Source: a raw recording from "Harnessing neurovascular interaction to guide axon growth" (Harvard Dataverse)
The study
The authors grow microvessels from human brain endothelial cells (hCMEC/D3, unlabelled) and GFP-labelled human brain pericytes in a collagen/hyaluronan gel inside a microfluidic device, for work on spinal cord repair. This barrier assay perfuses 4-kDa FITC-dextran through the gel, outside the vessels. No neurons or axons are described in it.

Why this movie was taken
It is one of many fields recorded with or without thrombin, a barrier-disrupting control. The file name indicates static culture (read as grown without flow) and names no thrombin; the paper gives culture day 5. Cells and dye are inferred from the paper. Live, one confocal plane, a single grey channel (488 nm): GFP pericytes are bright cells, dextran is a diffuse signal, and spaces without dye look dark. A field need not contain a lumen. 72 frames, 60 s apart: frames 1-60 are 0-59.0 min and frames 61-72 are 65.3-76.4 min, joined across a pause. Time 0 is frame 1; perfusion onset and pump rate are unrecorded. 0.82 µm/pixel. Smoothed and shrunk; fixed contrast, gamma 0.7; brightness not comparable between movies. Not registered, so gel or focus drift can move cells or take them out of plane.

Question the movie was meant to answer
How is dextran distributed in the gel, cells and any lumens over time without thrombin?

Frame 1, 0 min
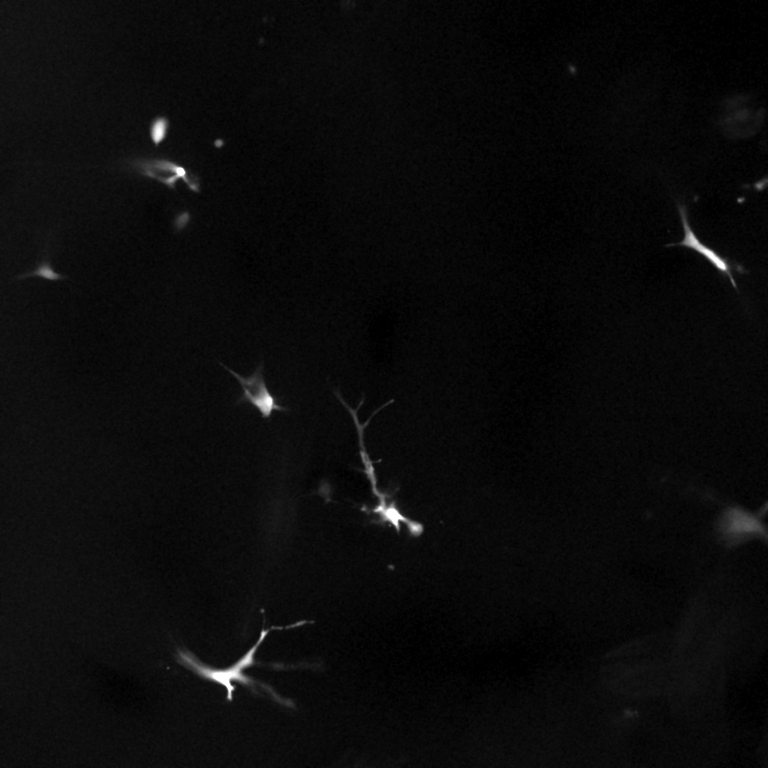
Human brain pericytes share a collagen/hyaluronan gel with unlabelled brain endothelial cells, which can assemble into hollow microvessels. In the brain, endothelial tight junctions restrict the passage of solutes between cells, and pericytes on the vessel wall help stabilise that barrier. The assay tests this from the outside: 4-kDa FITC-dextran is small enough to spread through the gel's pores, so a sealed lumen should stay dark as the surrounding matrix fills, while a leaky one should fill too. No thrombin is named here, so any entry would reflect baseline permeability or open vessel ends.

At this moment the gel holds little detectable dextran, and the GFP pericytes stand out against a nearly black matrix. They are scattered and mostly spread, with branched processes. The central cell extends a long, forked arm from a compact body that also carries a rounded knob, perhaps a bleb or a blunt protrusion. Such shapes suggest adhesion to the matrix and probing of it, though one frame cannot show movement. A few small, rounded bodies may be poorly spread cells or debris, and blurred ones probably lie out of plane. No lumen can be identified yet: without dye around it, an unlabelled vessel would be as dark as empty gel.

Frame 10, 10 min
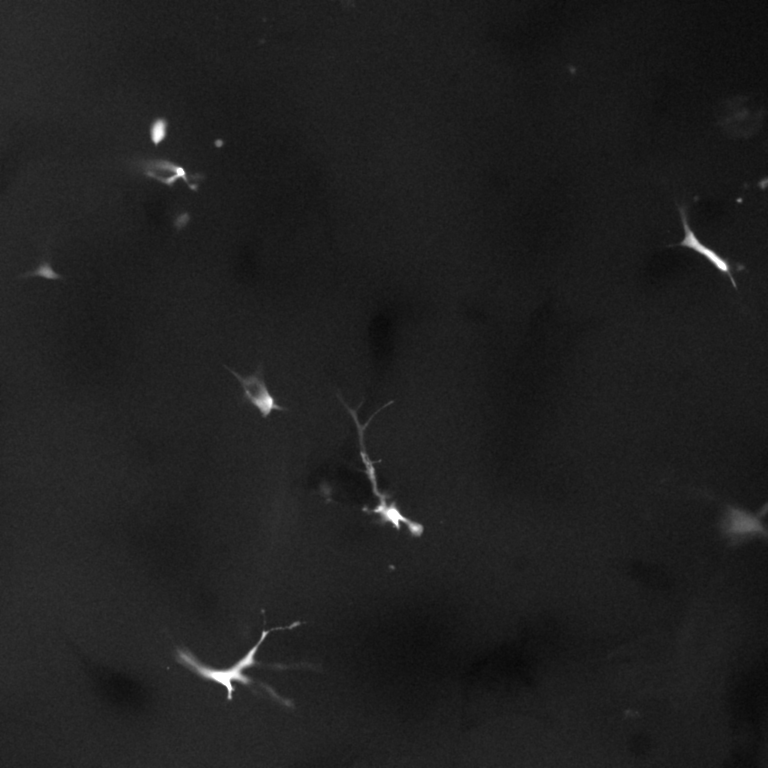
Dextran is now entering the gel: the matrix between cells brightens with increasing speed over the 10 minutes, most clearly after about 4 minutes, while the pericytes keep their overall shape. The gel around the far-left pericyte gains dye somewhat faster than the gel around the central one, so the source probably lies on that side. A 4-kDa dextran should pass easily through a hydrated collagen/hyaluronan mesh, so this rise fits diffusion, perhaps helped by interstitial flow.

The filling gel leaves several darker patches, including one beyond the forked arm of the central pericyte, one beside its body and broader ones lower in the field. Some were already faintly visible at the start. They hold less dye than their surroundings and could be lumens, unlabelled endothelial cell bodies or less accessible matrix. Their soft edges in one plane cannot show which, so this is not yet evidence of a barrier.

On the lowest pericyte's thin upper branch, a swelling slides roughly 5 µm toward the body, leaving the thread ahead of it thin and faint. Cytoplasm is probably being drawn back by local actin remodelling, while the thicker arms hold.

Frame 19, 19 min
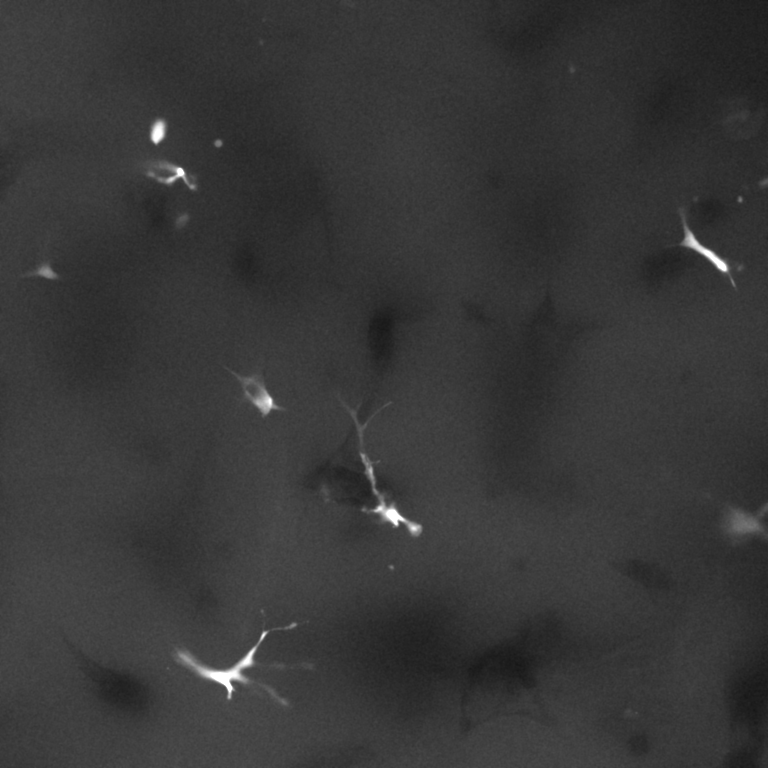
Dextran keeps loading the gel, and the spreading dye now outlines cells that carry no GFP. The matrix brightens steadily, without a visible plateau, while several patches lag behind and gain sharper edges. One at the lower left tapers into a tail, another low in the field extends thin, leg-like processes, and the patch beside the central pericyte becomes angular. These outlines favour unlabelled cell bodies, probably endothelial, over pockets of inaccessible gel. An intact plasma membrane blocks a 4-kDa dextran, and endocytosis would take up little in this time.

This exclusion shows that the cells keep dye out of their cytoplasm; it does not test the junctions between them. No patch shows a clear wall around a hollow interior, so a lumen remains unproven. The broad, blurred shadows may be cells or vessels above or below the plane.

The pericytes largely hold their shape. Their faintest processes lose contrast as the dextran background rises, so that fading alone is not retraction.

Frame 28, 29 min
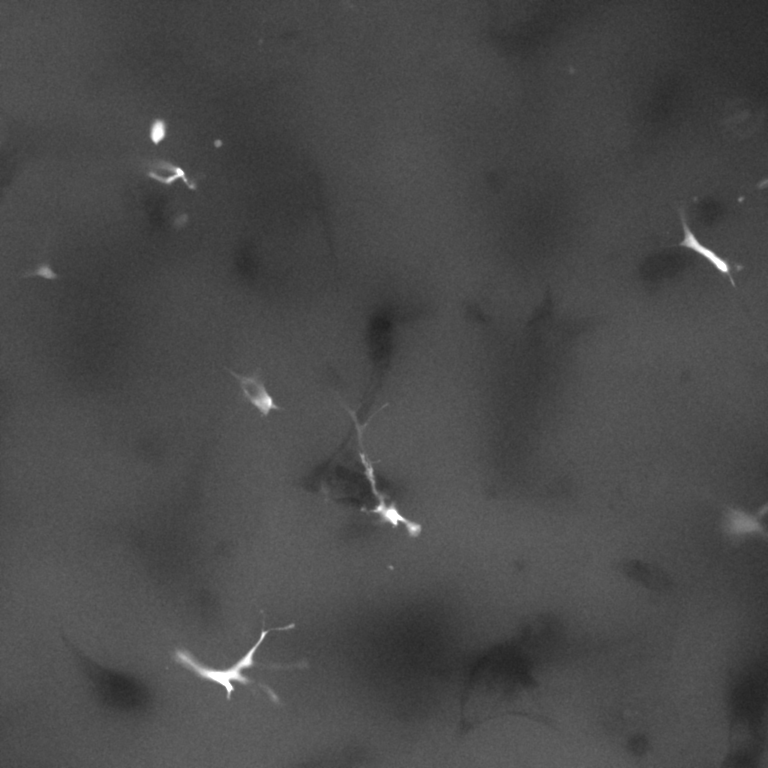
Dextran is still accumulating in the matrix with no sign of a plateau, and the unlabelled cells continue to exclude it, so their finer anatomy emerges. The dark cell beyond the central pericyte's forked arm now shows a thin process reaching toward the fork, and the angular cell beside that pericyte's body tapers toward the same place. The pericyte may therefore lie along an endothelial strand, though one plane cannot prove contact. Low in the field, another cell's arched process becomes distinct. All were faintly present earlier, so the dye is probably revealing them rather than the cells growing.

The dark areas brighten too, by roughly half, in nearly the same proportion as the gel. Progressive filling would make them catch up; a fixed fraction better fits dye above and below cells thinner than the optical section, so it is not evidence of leak. The broad central shadow stays dimmer than the matrix but has no resolved wall, so a lumen remains unproven.

The lowest pericyte withdraws two fine branches by about 10 µm each, probably by local retraction. Its lower right tip moves inward as a blunt swelling, and the faint thread on its upper branch disappears. Its main arms hold.

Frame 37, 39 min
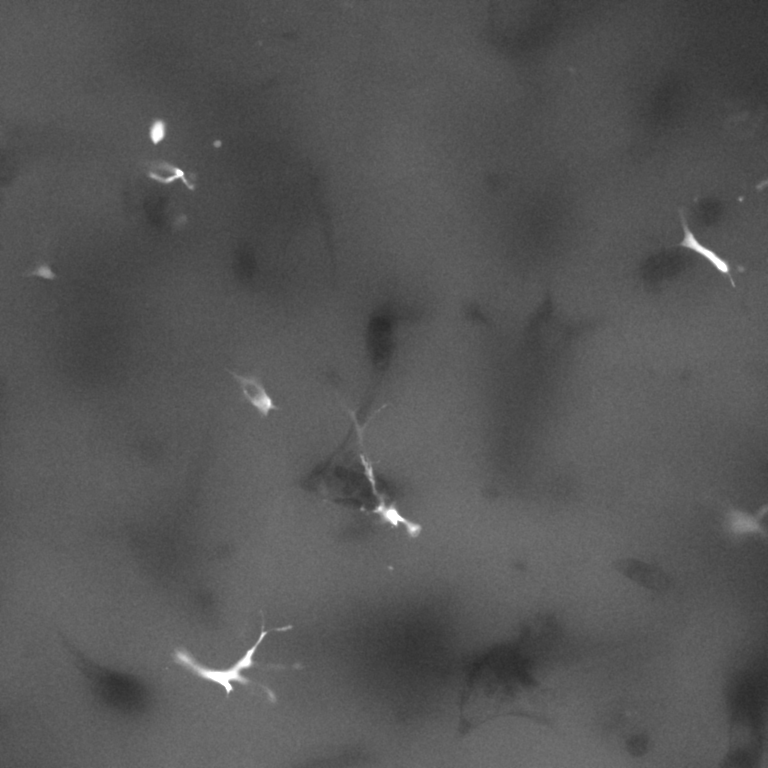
Dextran keeps loading the matrix, gradually and still without a clear plateau, and the unlabelled cells remain dimmer than the gel around them. The contrast now picks out a spindle-shaped cell to the lower right, with a pointed end, and sharpens the thin processes of the cell low in the field. Their positions barely change, so the dye is probably still revealing existing anatomy. Such lasting exclusion fits living cells with intact membranes, but it still says nothing about junctions.

The angular cell beside the central pericyte looks mottled, with paler areas inside its outline. A thin or lobed cell with dye-filled gel above, below or between its parts would look like this, so the paler areas need not mean entry. The broad central shadow also persists without a resolved wall, and no lumen can be scored.

The pericytes' bodies are nearly stationary, but the lowest one keeps withdrawing its fine tips. The middle and lower right tips each move roughly 3 to 5 µm toward the body, the lower one as a bright blunt end. The rest of the field shifts by less than 1 µm, so this is local retraction rather than drift.

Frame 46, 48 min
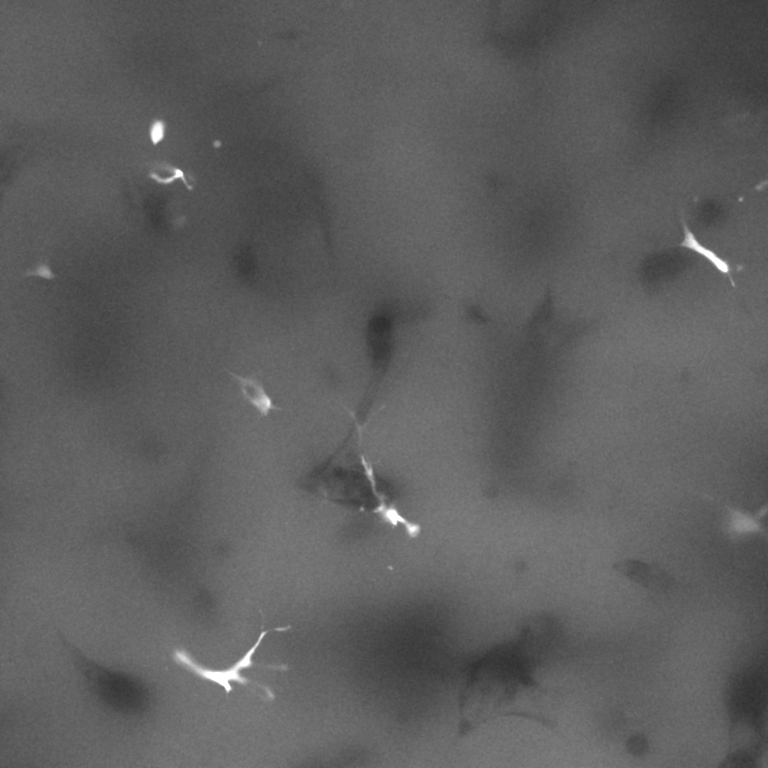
Dextran loading is slowing: the matrix gains about 14% over these 9 minutes, at roughly half its fastest earlier rate, as expected when the gel approaches the concentration of its source. It is still clearly filling, without a plateau. The unlabelled cells still exclude the dye. The process from the dark cell beyond the fork now reads as an almost continuous strand, passing the central pericyte's forked tip and reaching the angular cell. This strengthens the idea that two endothelial cells are linked there with a pericyte alongside, but it shows neither a junction nor a lumen.

The broad central shadow keeps its pointed projections at its upper end and remains dimmer than the gel. It could be a spread cell or a multicellular cord partly out of plane; without a resolved wall, its exclusion cannot be credited to a vessel barrier.

The lowest pericyte draws its thin middle right branch in by about 10 µm, faster than before, while its thick arms stay put. The tip travels inward steadily as a brightening, blunt end, as expected if cytoplasm gathers there during retraction. Focus loss alone would dim it, so cytoskeletal retraction or loss of tip adhesion is likelier.

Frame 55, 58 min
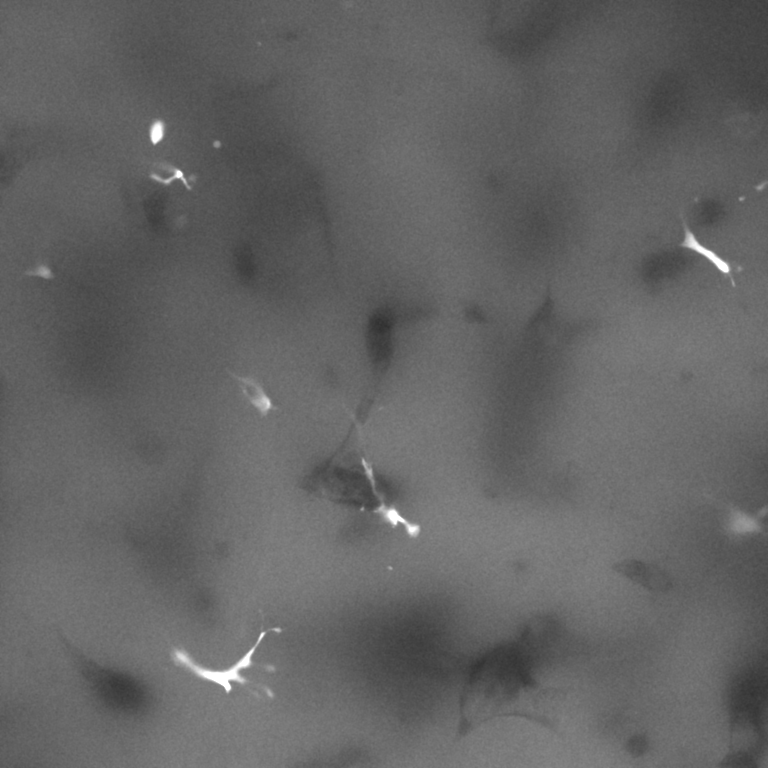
Dextran loading keeps slowing but has not stopped: the matrix gains about 9% over these minutes, so the gel is approaching, not yet at, balance with its supply. The unlabelled cells remain dimmer than the gel by a nearly constant fraction, including the linked pair beside the central pericyte and the cell low in the field, whose arched process stands out clearly. Their membranes still appear to exclude dye, but no walled lumen can be scored, so junctional permeability remains untested.

The lowest pericyte continues to shorten its fine branches. Its middle right tip travels inward by about 10 µm, steadily and as a bright blunt end. Its upper tip shortens by about 7 µm, mostly in one step when the faint end beyond the swelling disappears. The lower right tip and thick arms barely move. This fits local actomyosin retraction or loss of tip adhesion better than whole-cell detachment.

The central pericyte's fork fades slightly further while its body holds position. Its stem has dimmed gradually since the start, even above the rising dextran, so thinning, GFP bleaching or slow focus change could each contribute.

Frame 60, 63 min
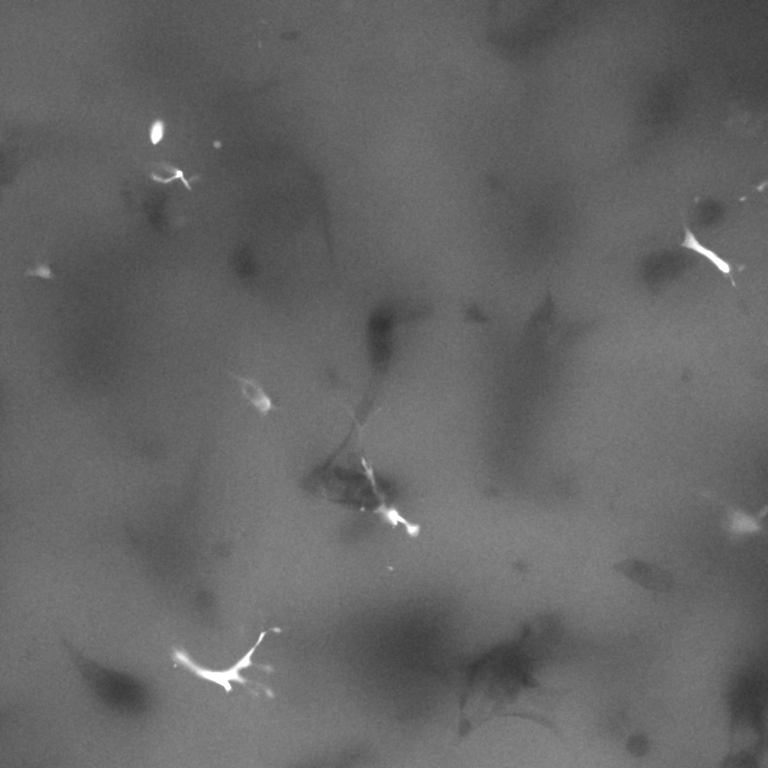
Dextran loading is now slow: the matrix gains only about 3% in the last five minutes, so supply and spread are coming close to balance. This frame falls at about 59 min by the acquisition record. The unlabelled cells still stand out as dimmer bodies, with no obvious filling, consistent with intact plasma membranes. The spindle-shaped cell and the broad central shadow keep their outlines, but neither shows a wall around a hollow interior, so junctional permeability is still untested.

The central pericyte's fine fork remains just visible, including its right-hand prong. Its clarity varies a little from frame to frame, which probably reflects focus, on top of the gradual dimming of its stem.

The lowest pericyte's right-hand tips and thick arms stay almost in place, the middle tip moving only a few micrometres, so its earlier shortening has slowed. A faint filament above its upper arm, which had been dimming for some time, is lost, through retraction, bleaching or by leaving the plane.

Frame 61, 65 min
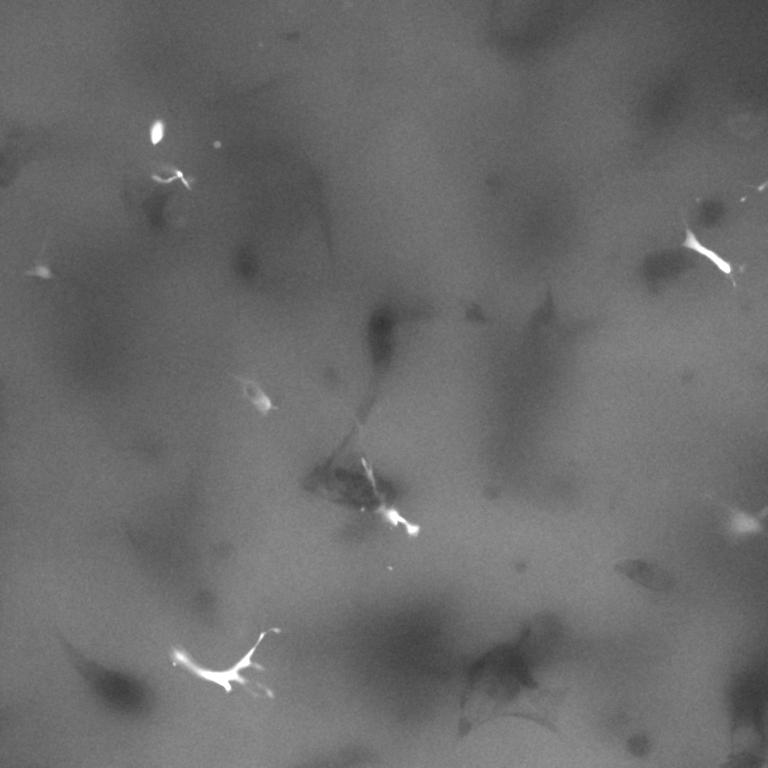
Dextran has risen by about 7% since the previous frame, and the unlabelled cells remain dimmer than the gel by the same fraction. By the acquisition record these frames are about six minutes apart, across the pause (59 to 65 min), so the step is probably continued loading, with some possible contribution from restarting the imaging. Exclusion looks unchanged.

The plane sampled may also have shifted slightly. The central pericyte's fork is fainter and the strand beside it softer, while the far-left pericyte's thin process and the tail of the lower-left unlabelled cell are a little sharper. Fading and sharpening together in separate cells point to a small focus change rather than coordinated remodelling.

The lowest pericyte's middle right branch is about 7 µm shorter while its thick arms hold. Its tip is brighter, not dimmer, and it continues the inward course seen before the pause, so retraction is likelier than loss of focus.

The plane still reveals no walled lumen, leaving junctional permeability untested.

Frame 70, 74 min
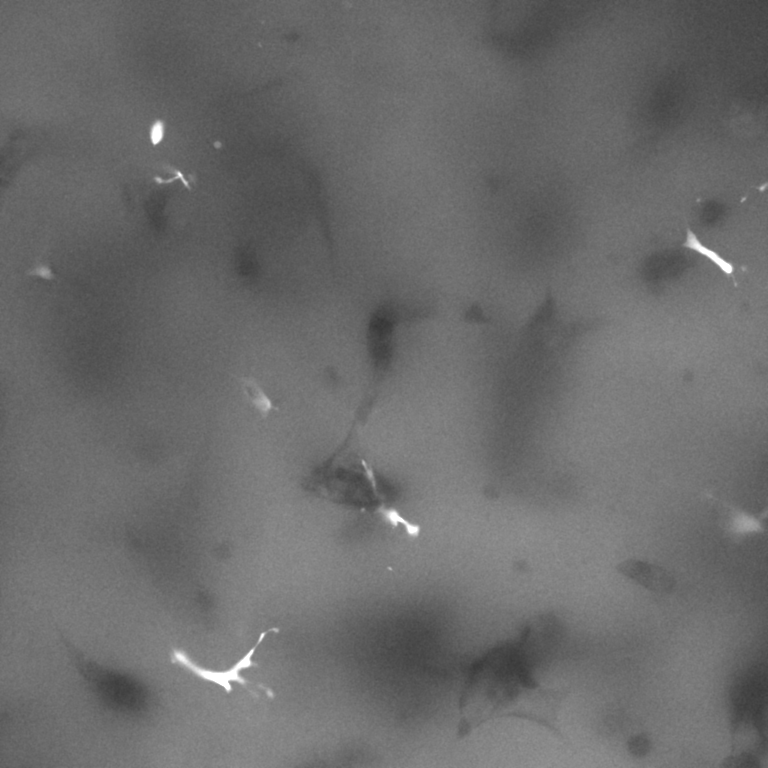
Dextran in the gel now stays nearly level, rising only about 1% in nine minutes, so supply and spread are close to balance. The unlabelled cells still look dimmer than the matrix by an unchanged fraction. Exclusion without obvious filling fits intact plasma membranes, but the broad central shadow keeps its extent and pointed projections without gaining a wall around a hollow interior. Junctional permeability therefore remains untested.

The pericytes' bodies and thick arms hold position, but the lowest cell keeps withdrawing its middle right branch. The tip moves in by roughly another 5 µm and nearly merges with the arm, leaving a short stump, so this retraction continued through the pause. The lower right tip stays in place, and the upper one shortens by no more than about 2 µm.

Fine processes on the far-left and mid-left pericytes fade, and the lower-left unlabelled cell's tail softens, while the low cell's arched process stays distinct. These mixed changes probably reflect slight focus drift rather than a coordinated response.

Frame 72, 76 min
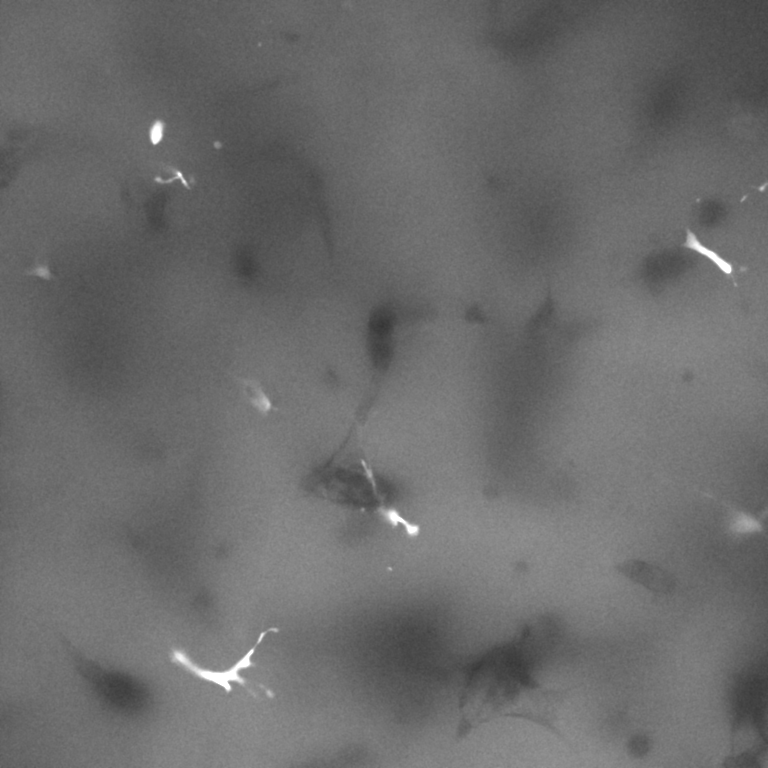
Over these last two minutes the system does not visibly change: dextran stays nearly level in the matrix, and the unlabelled cells remain dimmer than the gel around them. The pericytes' bodies and thick arms hold position, and the lowest cell shows no further shortening. Slight changes in the clarity of fine processes, such as those of the mid-left and far-right pericytes, are within what a small focus shift would produce.

The steady state suggests that dye supply and spread are close to balance, while continued exclusion fits unlabelled cells, probably endothelial, whose membranes are still intact. The strand beside the central pericyte still joins the two darker cells in projection, and the broad central shadow still lacks a wall around a hollow interior. This field therefore ends as evidence for gel loading and cellular exclusion without named thrombin; with no identifiable lumen, it cannot show whether endothelial junctions are tight or leaky.

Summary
Dextran supplied outside any vessels spreads through the hydrated gel, while intact plasma membranes keep it out of cells. Unlabelled cells, probably endothelial, therefore appear as darker bodies. At 0 min the gel was nearly free of dye and only GFP pericytes stood out. Dextran rose clearly by 10 min, slightly sooner around the far-left pericyte, and loaded fastest from 10 to 29 min. It then slowed, gaining about 14% from 39 to 48 min, 9% from 48 to 58 min and 7% across the recording pause. It stayed nearly level only from 65 to 76 min, when supply and spread were probably close to balance. Mid-movie labels run up to about 4 min ahead of acquisition time because the pause was spread across the frames.

Dye revealed the unlabelled cells' tails, arched processes and a strand beside the central pericyte, without obvious filling or migration. Pericyte bodies and thick arms also held position, but the lowest cell withdrew its fine branches one after another. The lower right branch moved mainly from 19 to 39 min. The middle right branch moved mainly from 39 to 58 min and continued, more slowly, to about 74 min. Their tips became blunt and brighter as they travelled inward, which favours local retraction over defocus or bleaching.

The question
The movie answers this partly. Without named thrombin, dextran fills the gel broadly but unevenly (10 to 63 min), then stays nearly level from 65 to 76 min. Unlabelled cells remain dimmer than the matrix from 19 to 76 min, which fits exclusion by intact membranes. They brighten substantially, but in a nearly fixed proportion to the gel. This is expected if dye above and below the plane contributes, and it argues against progressive filling, although small uptake cannot be ruled out. GFP prevents any reading of dextran inside pericytes.

The lumen part is not answered. The broad central shadow lacks a resolved wall around a hollow interior in every frame, so persistent darkness there does not demonstrate a tight endothelial barrier, and no leak can be scored.

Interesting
1. Several pericytes lose fine processes, while bodies stay anchored. The lowest cell's upper and middle right branches end roughly 30 and 50 µm shorter. This could be contraction, or a response to perfusion or light. I am confident of retraction in the lowest cell, but not of its cause, and have low confidence in a shared response: the central pericyte's fork fades gradually, which bleaching or focus could also produce. Test with z-stacks, a membrane dye, no-perfusion and low-light controls, and a ROCK inhibitor.

2. The central pericyte overlaps a strand joining two unlabelled cells (clearest at 48 to 76 min). It could be bridging or guiding an early endothelial cord. The overlap is clear, but contact and cell identity are uncertain. Test with 3D imaging and CD31, N-cadherin and basement-membrane staining.

3. The angular cell and the spindle-shaped cell have paler interiors inside darker outlines (48 to 76 min). These may be thin cells, dye-containing vesicles or small cavities. Thinness is likeliest, with low confidence. Test with confocal stacks, dye washout, endocytosis inhibition and a membrane label.

